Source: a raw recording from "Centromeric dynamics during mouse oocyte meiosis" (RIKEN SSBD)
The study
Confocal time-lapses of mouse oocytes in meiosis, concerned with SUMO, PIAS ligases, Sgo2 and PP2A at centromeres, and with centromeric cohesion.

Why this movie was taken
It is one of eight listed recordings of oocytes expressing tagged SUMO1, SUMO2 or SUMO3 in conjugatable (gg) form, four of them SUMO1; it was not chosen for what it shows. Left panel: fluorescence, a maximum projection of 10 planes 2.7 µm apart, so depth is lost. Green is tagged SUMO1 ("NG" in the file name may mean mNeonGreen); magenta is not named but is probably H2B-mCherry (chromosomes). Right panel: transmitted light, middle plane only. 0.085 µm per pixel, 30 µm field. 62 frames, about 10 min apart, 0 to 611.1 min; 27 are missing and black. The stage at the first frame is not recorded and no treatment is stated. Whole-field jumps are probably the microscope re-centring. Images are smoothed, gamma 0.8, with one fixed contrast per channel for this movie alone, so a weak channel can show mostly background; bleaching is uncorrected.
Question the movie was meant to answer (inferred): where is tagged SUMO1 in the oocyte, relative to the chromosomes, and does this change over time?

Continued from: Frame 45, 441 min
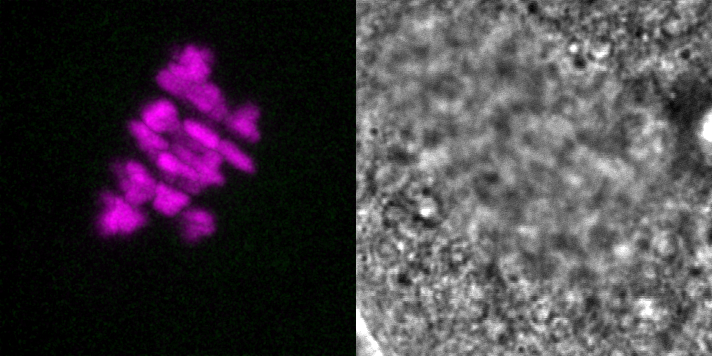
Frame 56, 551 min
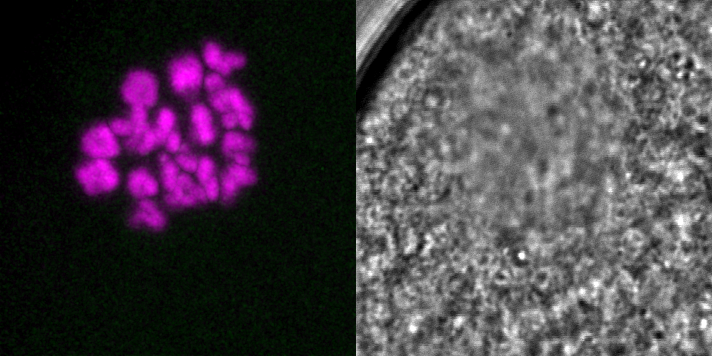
The oocyte probably held its imperfect metaphase I plate until at least 511 min, then its spindle tipped in depth, exposing the plate obliquely or nearly face-on. At 501 and 511 min the bivalents still form a band of about 18 by 10 µm, crossed by parallel rods. By 551 min they spread over a rounder 15–16 µm, with clear gaps between them. Several peripheral bodies now look round, as bivalents viewed end-on should, and granule-poor cytoplasm has a rounder outline, as a spindle seen nearer its axis would. Some inner rods still lie in view, so the tilt is incomplete, and partial loss of alignment remains possible. Roughly 18–20 bodies without two separated sets argue against anaphase I, about 9 h after envelope breakdown.

The oocyte's visible edge is now about 7 µm from the chromosomes, on a different side. Actin-driven spindle migration could contribute, but the whole cell may have rolled, which would also explain the tilt.

A weak SUMO1 signal now follows the chromosomes. It begins to emerge at 491–511 min, and at 551 min is about 40% above the cytoplasm just beside them, while SUMO1 in the cytoplasm has risen too, perhaps as more tagged protein is made. It is diffuse, without paired centromeric spots. Chromosome brightness has hardly changed, so simple leakage from that channel is unlikely, but a better view with the spindle nearer the cell edge could help reveal it.

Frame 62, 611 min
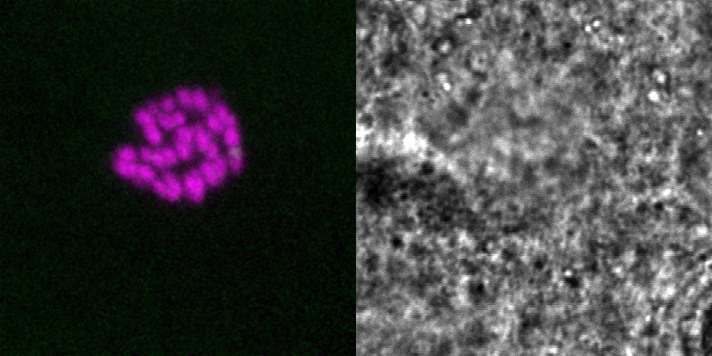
The oocyte has very probably completed anaphase I during this hour and now holds one of the two segregated chromosome sets, either just after division or entering meiosis II. Its chromosomes occupy about 11 by 10 µm, against 15–16 µm at 551 min, and both their projected area and their total histone signal are roughly halved. Some 16–20 smaller rods and two-lobed bodies remain, and the large round bivalents are gone. That fits 20 homologues whose sister chromatids stay joined at centromeres, probably by Sgo2–PP2A-protected cohesin, after separase cut the arms. A plate merely tightened or seen face-on should keep its total histone signal. About 10 h after envelope breakdown is also a usual time for this division.

Separation itself was not captured, and no second set is visible, so it probably lies outside the imaged volume. In transmitted light a sharp boundary runs in from one side and ends close to the chromosomes; it could be the furrow or edge of a forming polar body.

The weak, diffuse SUMO1 signal still follows the chromosomes, about 30% above the adjacent cytoplasm. A new, much brighter patch of about 1 µm overlaps one peripheral chromosome. Other chromosomes lack such a patch, so it could be superposition, and no general pattern of centromeric spots is detectable.

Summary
The oocyte began with a germinal vesicle, probably at the end of prophase I arrest, with SUMO1 concentrated in its nucleus (0 min). The envelope broke down by 20 min, probably through Cdk1, and most SUMO1 signal was lost as nuclear contents presumably mixed into the much larger cytoplasm. A faint SUMO1 shell, probably envelope remnants, stayed around the chromosomes; it broke into clumps by 150 min, rounded into hollow bodies by 200–230 min and was gone by 341 min. By 70–110 min the chromosomes had condensed into about 20 bodies, probably bivalents held by chiasmata and arm cohesin. They reshuffled through a long prometaphase I, at 160–170 min around a transient hollow. From about 250 min, many became roughly parallel rods, probably stretched by unlabelled spindle microtubules, although their shared axis turned and wavered. They narrowed into a band about 11 µm deep by 421 min, an imperfect metaphase I plate that lasted until at least 511 min and then probably tipped. At 611 min a compact group of smaller bodies, with roughly half the area and half the histone signal, is very probably one set after anaphase I, although separation itself was not captured.

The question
The movie answers this largely. Tagged SUMO1 is clearly nuclear at 0 min, in the nucleoplasm, at the rim and in a probable envelope fold, overlapping some chromatin clumps. At 20–50 min a weak SUMO1 signal lies over the condensing chromosomes, with brighter patches at 20–30 min; it is almost gone by 70 min, and a separate round body by 110 min. From 110 to 321 min the visible SUMO1 lies mainly around or away from the chromosomes, as shell fragments and then rounded bodies. Occasional overlaps spill past chromatin or separate later, favouring superposition. From about 491 min a weak, diffuse excess reappears over the chromosomes, about 40% above adjacent cytoplasm at 551 min and still present at 611 min, when one chromosome also carries a bright patch. No centromeric pattern is resolved, but projection, fixed contrast, bleaching and the lack of a centromere marker mean a weak one cannot be excluded.

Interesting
1. A SUMO1 outline persists around the chromosomes after breakdown, gathers into strands (110–130 min), fragments, and rounds into hollow bodies that disappear before the plate forms. Pore-bearing envelope membrane closing into vesicles would explain this; microtubule-organising centres are less likely, since they should persist at the poles. The sequence is fairly certain and recurs in sister recordings; the identity is not. Test with lamin, nucleoporin, RanGAP1 and pericentrin staining, endogenous SUMO1, and a non-conjugatable SUMO1 control.

2. The germinal vesicle carries a wrinkled SUMO1-bright sheet on one side just before breakdown. This could mean local softening or cytoskeletal pushing. I am moderately confident of the folding, but one frame gives no cause. Image lamin and pores in 3D every minute, with actin or microtubule inhibitors.

3. The chromosome assembly turns by about 15–18° between 270 and 281 min and then back by about 10° by 291 min, and a SUMO1 body outside it moves the same way. Rocking of the spindle or of the whole oocyte is likelier than steady circulation. The in-plane motion is fairly certain, its source is not. Track microtubules, kinetochores and the cell outline in 3D, and inhibit Eg5 or actin.

